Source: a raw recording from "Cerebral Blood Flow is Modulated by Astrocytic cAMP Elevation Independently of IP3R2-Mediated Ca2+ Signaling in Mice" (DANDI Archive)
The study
The authors ask whether a rise in astrocyte cAMP changes the diameter of brain blood vessels, and whether this needs calcium release through the IP3 receptor type 2. bPAC, a bacterial enzyme that makes cAMP under blue light, is expressed in mouse cortical astrocytes by AAV.

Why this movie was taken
It is one of many recordings of astrocyte calcium in bPAC and control mice given blue light; it was not chosen for what it shows and may be uneventful. Awake female C57BL/6j mouse, about 10 weeks, somatosensory cortex from above, one-photon macroscope. Left: fluorescence of a red astrocyte calcium indicator (brighter when calcium rises); vessels are dark, single cells not resolved. Right: smoothed change from the first 14 s, -36.3% (black) to +36.3% (white), mid-grey none. Blue light 14.2 to 15.2 s; the even flash then is light leaking into the camera. Blood volume, movement and bleaching also change brightness; neither motion nor bleaching was corrected. Clip 0 to 89.4 s, an excerpt of a longer recording; 150 frames, 0.6 s apart, each averaging 3 raw frames. Contrast fixed, gamma 0.7 (left). Orientation may be rotated or mirrored; scale not recorded.

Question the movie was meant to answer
Does the astrocyte calcium signal change after the blue-light pulse and, if so, when, where and in which direction?

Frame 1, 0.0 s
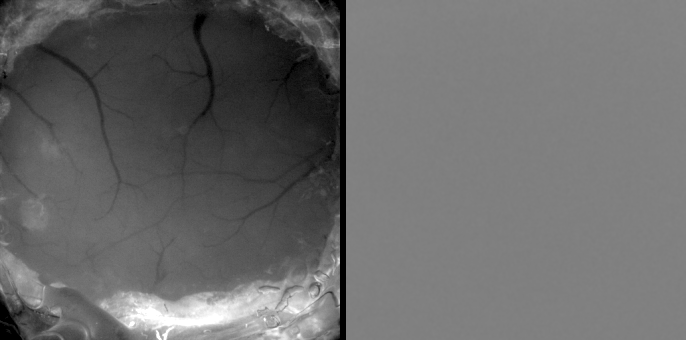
Astrocytes tile the somatosensory cortex of this awake mouse, their fine processes reaching synapses and their endfeet wrapping vessels. The pooled calcium indicator signal of many such cells, plus scattered light, makes the diffuse glow of the tissue. Pial vessels cross it as dark, tapering trees because blood carries no indicator and haemoglobin absorbs light. The glow is uneven across the cortex, which may reflect patchy viral expression or uneven illumination, so it cannot be read as a map of calcium level. The bright rim is probably bone and cement around the window.

In other work, astrocyte calcium comes largely from endoplasmic reticulum stores through IP3 receptor type 2, and in awake mice noradrenaline released during arousal can raise it across wide areas. The session name indicates that these astrocytes carry bPAC, so the light pulse at 14.2 s should make cAMP inside them, bypassing their receptors. cAMP could then alter calcium, for example through PKA acting on IP3 receptors, and might change vessel diameter.

For now the astrocyte network is at rest before stimulation: the change map is almost uniformly at its no-change level, with no local hotspot or spreading wave. This shows that calcium is near its own baseline average, not that it is low or silent.

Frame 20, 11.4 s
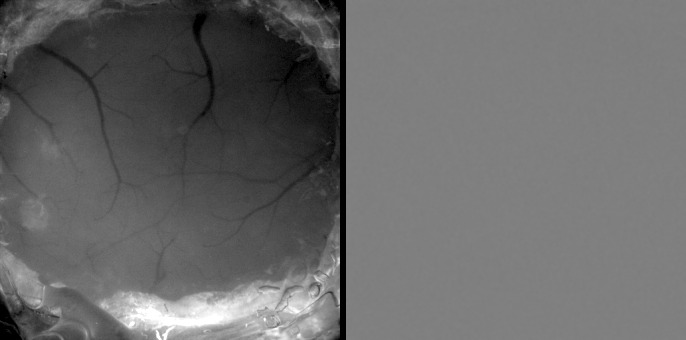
The astrocyte network stays near its baseline for these 11 s: no patch of cortex rises or falls on its own and no wave spreads. The change map drifts by only about 1%, dipping near 2 s and rising near 7-8 s, and each drift reverses within seconds. In the later rise the bone rim changes less than half as much as the tissue, while the large pial vessels brighten slightly more than it does. Lamp flicker should scale everything equally, so slightly less blood in the cortex, perhaps with a small calcium change, fits better. The pial vessels keep their course and show no obvious change in width at this resolution.

Because the mouse is awake, a burst of arousal could have released noradrenaline and raised astrocyte calcium widely; nothing large appears here, so the animal was probably fairly quiet. Small events in single processes or endfeet could still be occurring, since they would average out in this pooled signal. The steadiness also means bleaching is slight so far, so a clear, lasting departure after the blue light would stand out.

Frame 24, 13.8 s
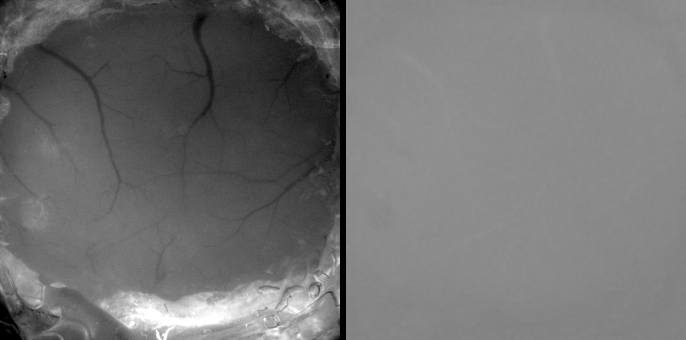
The astrocyte network appears to leave its resting level before the blue pulse: from about 12.6 s the signal climbs in each successive frame, reaching roughly 3% above baseline across most of the exposed cortex. The bone rim and the pale patch at the cortex's edge rise less, which argues against lamp drift, since that should scale everything equally. The rise began too early for bPAC to have caused it.

One plausible cause is arousal or movement: noradrenaline could be triggering IP3-dependent calcium release in many astrocytes at once. The earlier guess of a quiet animal may no longer hold.

Faint brighter lines follow one large pial vessel and a finer one. These could be endfoot calcium, or slight constriction letting more tissue light through; tissue movement or focus change is also possible, and falling blood volume could contribute to the wider rise. Any response to the pulse will now start from a rising signal.

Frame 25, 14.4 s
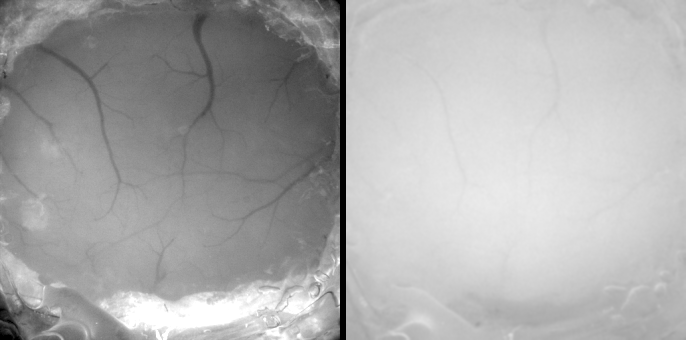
The blue pulse is now on, so any bPAC-expressing astrocytes should be starting to convert ATP to cAMP as the light activates the enzyme's flavin-binding domain. The cells' calcium cannot be read at this moment: the whole field jumps within one frame, tissue to roughly 22-30% above baseline and the bone rim to about 15-20%. That is mostly the expected light leak, far too abrupt and widespread to be astrocyte calcium release alone.

The pial vessels brighten less than the tissue and stand out as dark lines in the change map. Haemoglobin absorbs blue light strongly, so blood probably removes part of the stimulation light, or of any tissue fluorescence it excites. The darker lines are therefore not evidence of dilation, and the vessels keep their course with no clear change in width.

The earlier rise, whatever its cause, is hidden beneath the flash. Only signal that persists or develops after 15.2 s can show a response.

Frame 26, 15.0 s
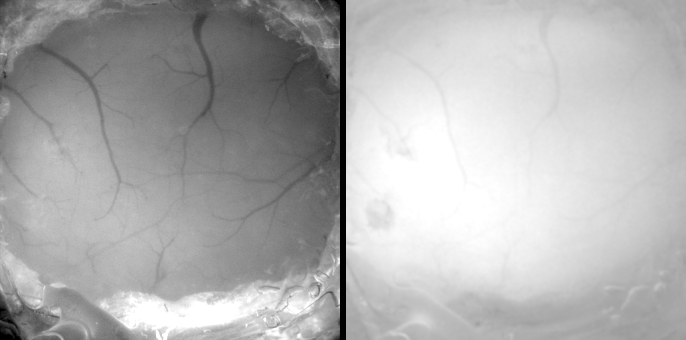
Astrocytes on the stronger flank and in mid-cortex are probably raising calcium while the blue pulse is still on. On that flank the tissue climbs from about 26% to 34% or more within 0.6 s, passing the map's +36% ceiling over a broad zone around the vessels; mid-cortex gains about 5%. The weaker flank does not climb, staying near 23%, and most of the bone rim dims slightly, so a steady or fading leak cannot explain the extra rise. Two pale patches within the stronger flank rise much less than the tissue around them. They may contain little responsive tissue, such as membrane or scar, or cells whose indicator was already near saturation.

The cause is still open. New cAMP could be promoting store release, but the climb that began before the pulse, possibly from arousal, may be continuing, and the light may have startled the mouse. Some red calcium indicators also brighten directly under blue light (PMC3586699). Vessels remain darker than the tissue without a clear width change, so dilation is not established. Persistence after the light ends would support a real calcium response.

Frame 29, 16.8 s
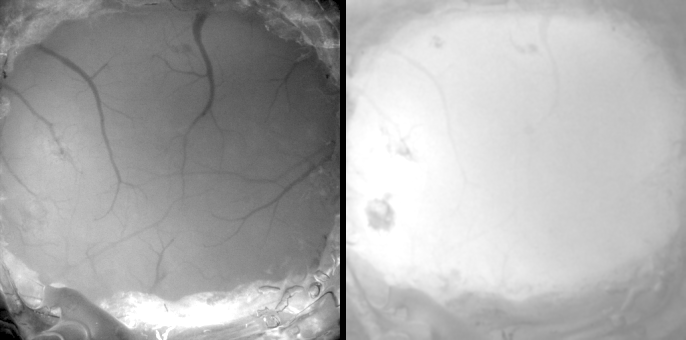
Astrocytes across the exposed cortex now appear to hold a raised calcium level after the blue light has ended. The tissue stays about 20% above baseline on the weaker flank, 27% in mid-cortex and around the +36% ceiling on the stronger flank. The rise is greatest at about 16.2 s, a second after the light went off, and has eased slightly by 16.8 s. Most of the bone rim drops only a few percent when the leak stops and then holds roughly 6-14%, following the tissue, so much of its remaining change is probably scattered tissue light. No front is seen, although the leak hides the onset. The stronger flank may have more bPAC or indicator, or have received more light.

A lasting calcium rise, perhaps driven by cAMP, fits best. Blue-light activation of R-GECO1 decays with a half-life of about 1 s or less (PMC3586699), so that effect alone should only fall after light-off. A control mouse given the same pulse gained about 10% at most, peaking later, so light or startle could contribute part. The low-response patches remain.

The vessel lines weaken once the light ends but persist, so absorption of blue light explains only part of them; blood also carries no indicator. No clear width change is seen.

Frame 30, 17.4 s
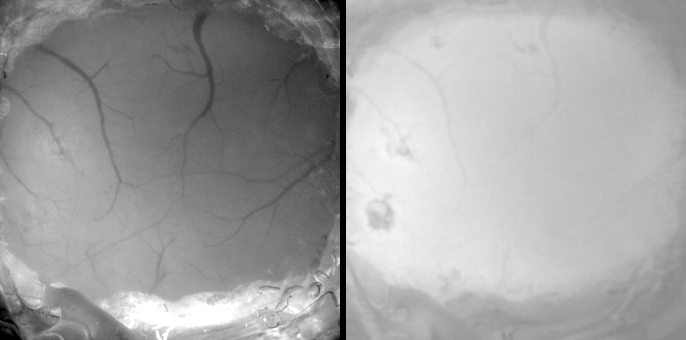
The astrocyte signal has begun to come down clearly from its peak. Within 0.6 s the tissue loses roughly 5% of baseline in mid-cortex and on the stronger flank and 3-4% on the weaker one, and even the strongest flank drops back below the map's ceiling. That is more than the flicker seen at rest, and the bone rim dims much less, so lamp drift is unlikely. The signal is still some 16-31% above baseline, stronger on the same flank, and no front of decline crosses the tissue.

Calcium pumps may be starting to outpace release. The last of a direct blue-light effect on the indicator, or extra blood absorbing tissue light, could also contribute.

The large pial vessels on the stronger flank and in mid-cortex remain lines that rose less than their surroundings, slightly clearer than at 16.8 s. Such lines are expected while the tissue is bright, because blood holds no indicator. Slight dilation or movement is possible too, but their width does not visibly change.

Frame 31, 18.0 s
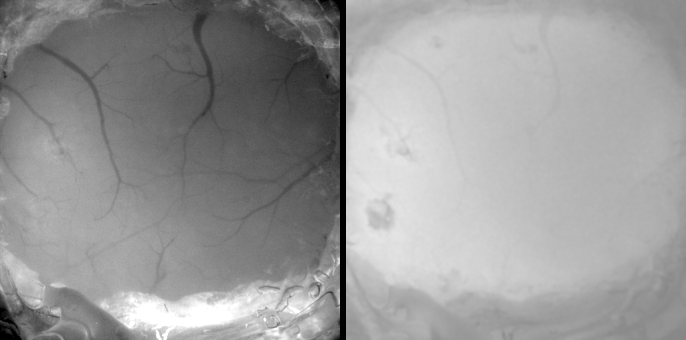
Astrocyte calcium probably continues to fall across the whole network, confirming that the drop at 17.4 s began a real decline. The stronger flank loses about 4.6% of baseline in 0.6 s and the weaker one about 2.8%, leaving mid-cortex about 19% up and the stronger flank about 25%. The flank difference persists and no edge of decline travels, so the cells seem to be recovering in parallel, probably as SERCA and plasma-membrane pumps outpace release. The low-response patches dim less than the tissue around them, which argues against lamp drift.

Each flank loses about the same share of its signal, roughly one sixth, as clearance of calcium at a common rate would produce. An evenly added loss, such as the same rise in blood volume everywhere, would instead take equal amounts from both flanks, so it is unlikely to be the main cause, though it may contribute. If bPAC has raised cAMP, it could outlast this calcium peak; in neurons, cAMP made by bPAC after a brief flash decays with a half-time near 10 s (PMC8522238). cAMP is not measured here.

The large pial vessels remain faint lines of lesser increase, without a clear width change, so dilation remains unproven.

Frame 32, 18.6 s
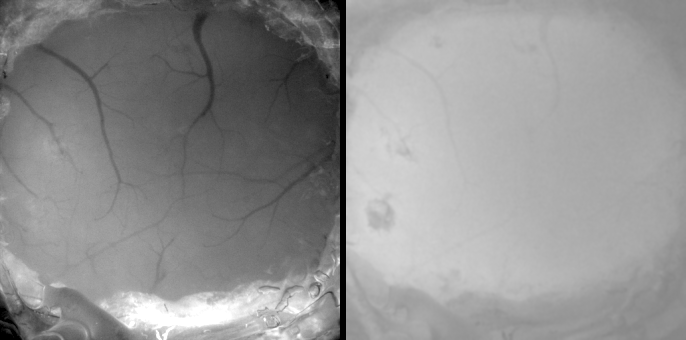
Astrocyte calcium probably keeps falling at much the same pace: the tissue loses roughly another 3-5% of baseline, leaving mid-cortex about 15% up and the stronger flank a little over 20%. The decline is still parallel across the cortex, and the low-response patches stand out less because the tissue around them is dimming toward their level. Clearance by calcium pumps remains a good explanation, though not the only one.

A fine surface vessel running obliquely across the lower cortex, faint at 18.0 s, is again a clear line that rose less than its surroundings, about as strong as near 16.2 s although the tissue is now much dimmer. It may be holding more blood, through slight dilation or filling. In other work, cortical blood volume often rises over a few seconds after activation, so absorption by haemoglobin could be part of the wider dimming. Movement or focus change could also produce such a line, and no width change can be resolved.

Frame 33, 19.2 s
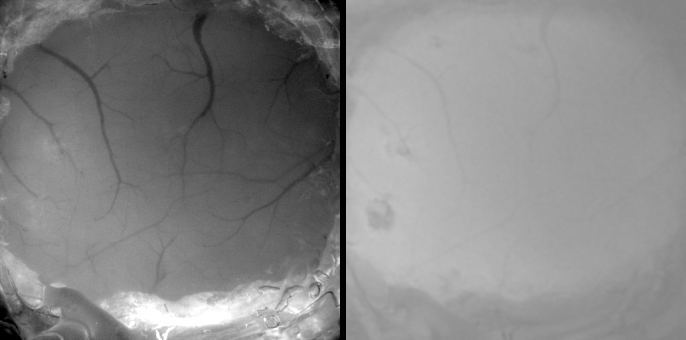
Some pial vessels may now hold more blood while the astrocyte signal continues to fall. The oblique vessel across the lower cortex is at its clearest as a line of lesser increase. The large mid-cortical and stronger-flank vessels keep most of their dark contrast, about three-quarters of that at 18.0-18.6 s or more, although the tissue signal has fallen further. If these vessels merely lacked the indicator, their contrast should shrink in step with the tissue, as it does for the low-response patches. Its persistence hints at a separate process such as filling. The field has not shifted measurably, making sideways movement unlikely, though a focus change remains possible and no width change is resolved.

The tissue loses roughly another 4-5% of baseline, leaving mid-cortex a little over 10% up and the stronger flank about 15%. Calcium clearance probably contributes most, with haemoglobin absorption a possible share of the dimming. Whether cAMP, the earlier arousal or neuronal activity acts on the vessels cannot be told here.

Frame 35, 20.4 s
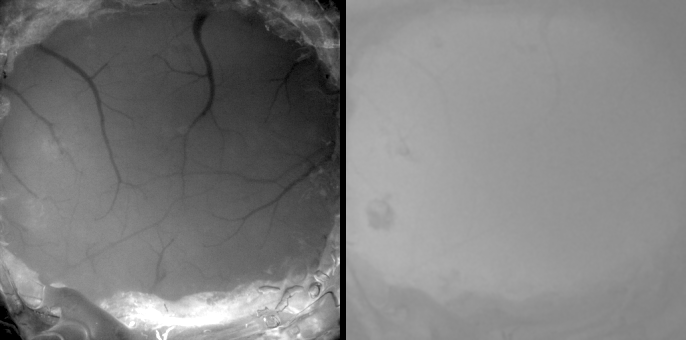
Astrocyte calcium probably keeps returning toward rest, now more slowly: the tissue loses about 3-4% of baseline over 1.2 s, well under half the earlier pace, leaving mid-cortex about 7% up and the stronger flank somewhat over 10%. No edge of decline crosses the cortex. Slowing near a new level is what pumps would produce as the calcium left to clear shrinks. Decay of a direct light effect is a weaker explanation five seconds after the pulse, given the half-life of about 1 s or less measured for R-GECO1 (PMC3586699).

The large pial vessels hold their dark lines to 19.8 s and then lose nearly half of that contrast within 0.6 s, while the oblique lower vessel fades more slowly and is still visible at 20.4 s. Any extra filling of the large vessels was therefore brief. Because the tissue dims fastest before these lines fade and more slowly as they do, filling of the visible vessels is unlikely to account for most of the dimming. Blood in deeper, unresolved vessels could still contribute.

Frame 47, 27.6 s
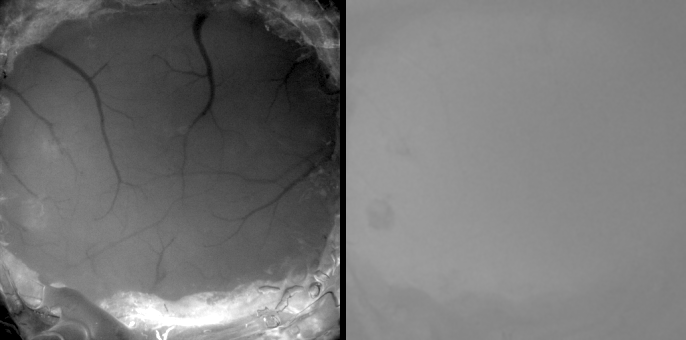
Astrocyte calcium probably stays modestly raised after the fast fall, then steps down. From 20.4 to 26.4 s the tissue barely changes, holding about 7% above baseline in mid-cortex and 10-11% on the stronger flank; it then drops about 3% within 1.2 s, leaving mid-cortex about 4% up and the stronger flank about 7% at 27.6 s, with the weaker flank close to rest. The low-response patches still stand out from the tissue around them, so an even lamp offset cannot explain the whole residue.

A shelf of several seconds suggests that something still opposes clearance. Lingering cAMP could sustain weak store release or calcium entry, and continued arousal would also fit. Slow relaxation of an indicator altered by blue light is harder to reconcile with a level shelf followed by a step down. No second calcium rise or travelling wave appears.

The pial vessel lines remain faint, return slightly around 24.0 s and fade again, without a clear width change, so lasting dilation of these vessels has no support here.

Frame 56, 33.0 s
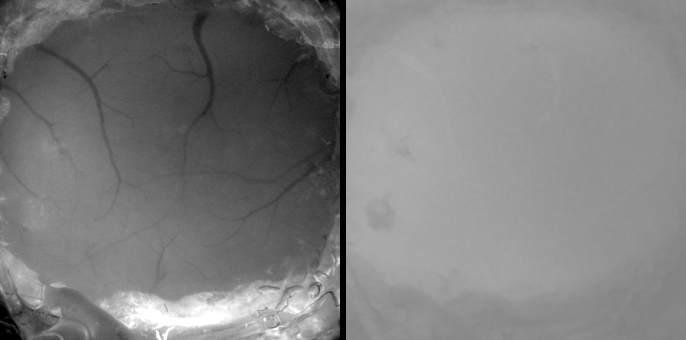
Astrocyte calcium probably starts a second rise, about 15 s after the blue light ended. The signal is lowest around 28.2 s, creeps up to 32.4 s and then climbs faster, leaving mid-cortex about 8% and the stronger flank 11-12% above baseline. The weaker flank joins in and no front is seen. The bone rim brightens less than the tissue and the low-response patches stand out more, which argues against lamp drift.

No light accompanies this rise, so direct excitation of the indicator by blue light cannot explain it. Lingering cAMP could be promoting new store release, but arousal with noradrenaline is at least as plausible, because a similar rise with bright vessel lines preceded the pulse.

The large pial vessels on the stronger flank and in mid-cortex now appear as faint lines that rose more than the tissue. Lower blood content could cause this and add to the wider brightening; endfoot calcium is also possible. One short upper stretch of the stronger-flank vessel is about 6% narrower than at rest, having drifted narrower since before the pulse, which suggests mild local constriction. The other vessels do not measurably change width.

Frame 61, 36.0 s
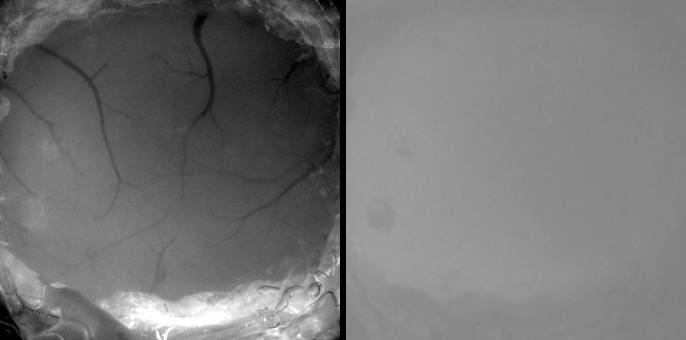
Astrocyte calcium probably peaks at about 33.6 s and then falls back, so the second rise was a brief event, not a renewed plateau. The tissue starts dimming by 34.2 s and by 36.0 s is roughly 4% above baseline in mid-cortex and 7% on the stronger flank, close to the level at 27.6 s. The fall is parallel across the cortex, and the low-response patches lose contrast as the tissue around them dims.

The bright lines along the large pial vessels fade at about the same time, leaving only a faint trace along the upper part of the stronger-flank vessel. This shared timing makes a blood-volume change more credible: vessels briefly holding less blood and then refilling would brighten and dim both. A short bout of arousal could produce that together with a small calcium rise. Such a brief event is harder to attribute to lingering cAMP, though cAMP could still support the residual tail. The upper stretch stays about 8% narrower than at rest while the tissue dims, so a local constriction seems to outlast the event; other vessels do not measurably change width.

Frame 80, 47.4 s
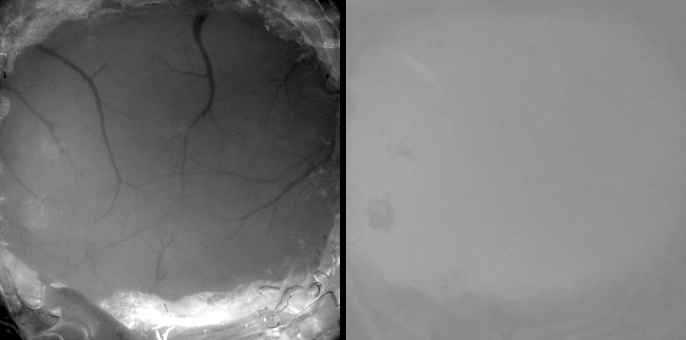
Astrocyte calcium probably waxes and wanes on its raised tail instead of settling to rest. The tissue stays low at 37.8 s, brightens by 39.6 s, dips at 40.8-41.4 s, rises to its highest around 45.6 s and eases slightly by 47.4 s, leaving mid-cortex roughly 7% and the stronger flank about 9-10% above baseline. The weaker flank rises too, without a travelling front. The low-response patches gain and lose contrast with each swing, which argues against lamp drift alone. Repeated small swings resemble fluctuating arousal more than one cAMP-driven response; a control mouse under the same protocol shows swings of similar or greater size. Lingering cAMP could still make the cells more excitable, and blood volume could contribute.

The upper stretch of the stronger-flank pial vessel shows a bright line by 39.6 s, keeps it while the tissue dips, and shows it more strongly at 47.4 s. This stretch has narrowed by about a tenth since rest, while the lower part of the vessel and the mid-cortical vessel keep their widths. Lasting constriction of one short segment fits better than endfoot calcium or a shift, and it runs largely independently of the tissue swings.

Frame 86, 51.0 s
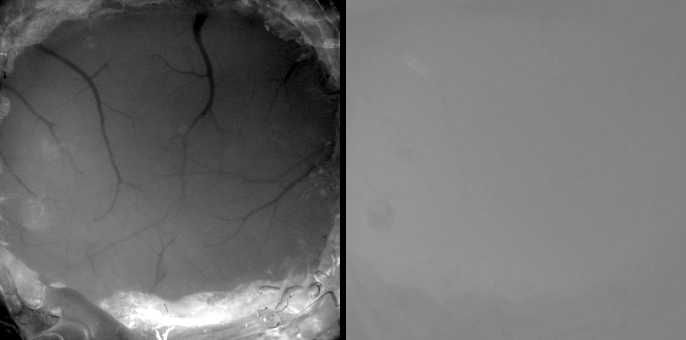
Astrocyte calcium probably completes another small swing and falls back toward rest. The tissue brightens slightly to 48.0 s, then dims steadily from 48.6 s, reaching roughly 3% above baseline in mid-cortex and 4-5% on the stronger flank, with the weaker flank near zero. This is lower than the 27.6 s tail. The decline is parallel across the cortex, and the low-response patches lose contrast as their surroundings dim. The bone rim dims too, though less, so some of the fall may be shared light or scatter.

Any cAMP still present is not holding the pooled signal high, which favours passing bouts of arousal over one sustained drive.

The mid-cortical vessel shows a faint bright line at 48.0 s that then fades, and by 51.0 s the lower stretch of the stronger-flank vessel looks faintly darker than its surroundings. These vessels may be refilling, adding to the dimming. The upper stretch of the stronger-flank vessel behaves differently: its bright line weakens but persists at 51.0 s, and it stays about a tenth narrower than at rest, so its local constriction has not relaxed with the tissue signal.

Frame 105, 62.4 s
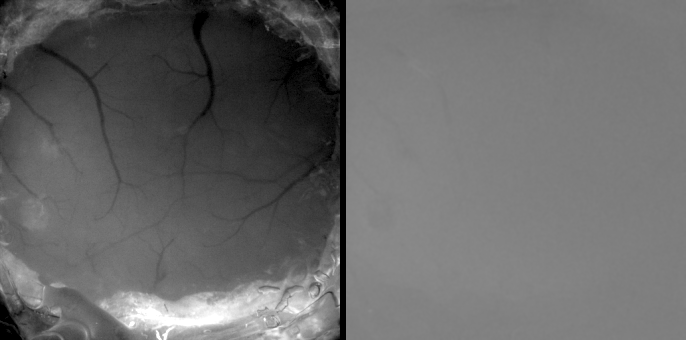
Astrocyte calcium probably goes through another brief swing and then returns close to its pre-stimulus level. The tissue wavers at a low level until 56.4 s, brightens to a peak around 58.2-60.6 s without a travelling front, then drops by 62.4 s to baseline in mid-cortex and 1-2% above it on the stronger flank. The weaker flank is about 1% below zero, where uncorrected bleaching could contribute. The low-response patches sharpen at the peak and fade with the fall, so lamp drift alone is unlikely. A swing this late fits fluctuating arousal better than one cAMP-driven response.

Several stronger-flank pial vessels now appear as faint dark lines; such lines are weak or absent at the peak and also show in the trough at 56.4 s. Vessels holding more blood whenever the tissue dims would explain this, strengthening the idea that haemoglobin absorption shapes part of these swings. The field has not shifted measurably, so movement is a weak alternative. The short upper stretch of the stronger-flank vessel is the exception: it keeps a bright core through both troughs and remains nearly a tenth narrower than at rest, consistent with continuing local constriction. Other vessels show no measurable width change.

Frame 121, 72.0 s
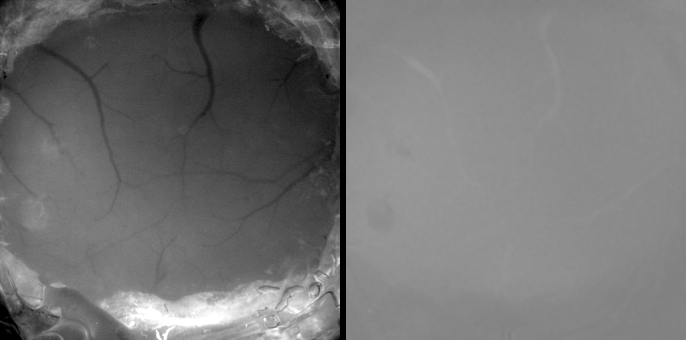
Astrocyte calcium probably rises again, nearly a minute after the blue pulse. The tissue flickers near baseline until 67.2 s, brightens by 69.0 s, dips at 70.8 s and then climbs quickly, reaching about 4-5% in mid-cortex and 6% on the stronger flank at 72.0 s. The weaker flank joins without a travelling front, and the low-response patches sharpen, so lamp drift alone is unlikely.

The pial vessels change with it: by 72.0 s the large vessels of the stronger flank and mid-cortex, and more faintly the oblique one on the weaker flank, brighten more than the tissue. Less blood in them would do this and would also lift the tissue signal, so part of the rise may not be calcium; in cortex expressing only GFP, vessel constriction at locomotion onset also raises apparent fluorescence (PMC12119086). Bright lines without clear dark partners argue against a sideways shift, and defocus should broaden the vessels, which does not happen: only the upper stretch of the stronger-flank vessel differs in width, remaining about a tenth narrower than at rest.

The pattern resembles the pre-pulse and 33 s rises, favouring recurring arousal over lingering cAMP.

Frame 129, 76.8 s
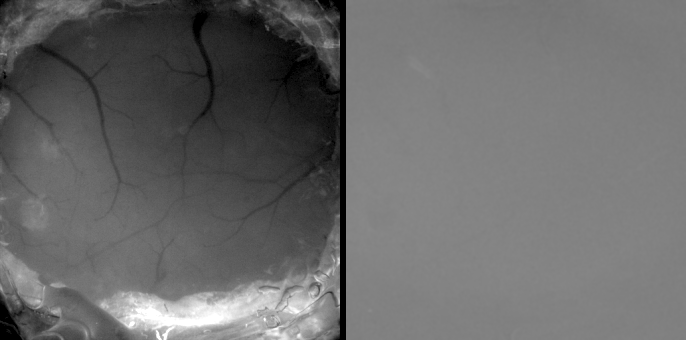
Astrocyte calcium probably completes another short swing and falls back almost to its pre-stimulus level. The tissue signal is highest around 72.6 s, loses nearly half of its rise by 75.0 s, then drops somewhat faster, leaving mid-cortex within about 1% of baseline by 76.8 s. The fall is parallel across the cortex with no travelling edge, and the low-response patches nearly vanish as their surroundings dim toward them.

The pial vessels change first: most of their bright lines are gone by 73.8 s, apart from a weak trace at mid-cortex at 75.0 s, while the tissue keeps most of its rise. Refilling of these vessels therefore does not explain the later dimming by itself, leaving room for calcium clearance or filling of deeper, unresolved vessels.

Only the upper stretch of the stronger-flank vessel keeps its bright line. It is still about 11% narrower than at rest, while the lower stretch and the mid-cortical vessel keep their widths. A lasting local constriction fits this better than a passing endfoot calcium rise or a small shift.

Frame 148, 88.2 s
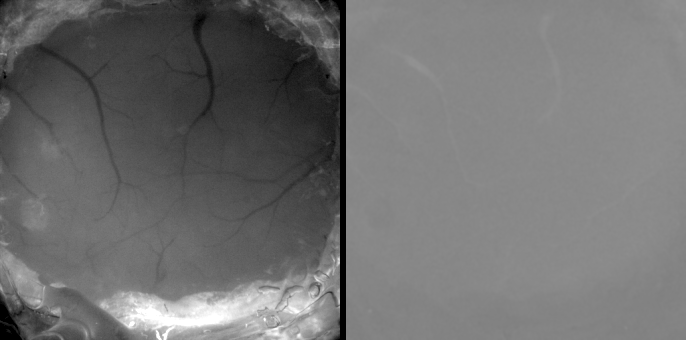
Astrocyte calcium probably makes another late swing, after the pooled signal dips to about 1-2% below baseline at 80.4 s. It recovers by 82.8 s, peaks around 85.8 s at roughly 4-5% and falls to about 2-3% by 88.2 s, with no travelling front. The dip shows no sustained rise more than a minute after the pulse, though bleaching could hide a small one.

The weaker flank now rises as much as the stronger one, unlike the response to blue light. A shared drive such as arousal, or a blood-volume change, would fit better than local bPAC or light dose.

The pial vessels already form bright lines by 81.6 s, while the tissue is at baseline, and the lines strengthen as it brightens. Vessels holding less blood could therefore lift the tissue signal, making calcium's share uncertain. Relief-like edges at the bone rim around 84.0-86.4 s accompany a real but tiny movement, a few percent of a vessel's width, consistent with the mouse moving during an arousal bout. The upper stretch of the stronger-flank vessel stays about 12% narrower than at rest; the other vessels do not measurably change width.

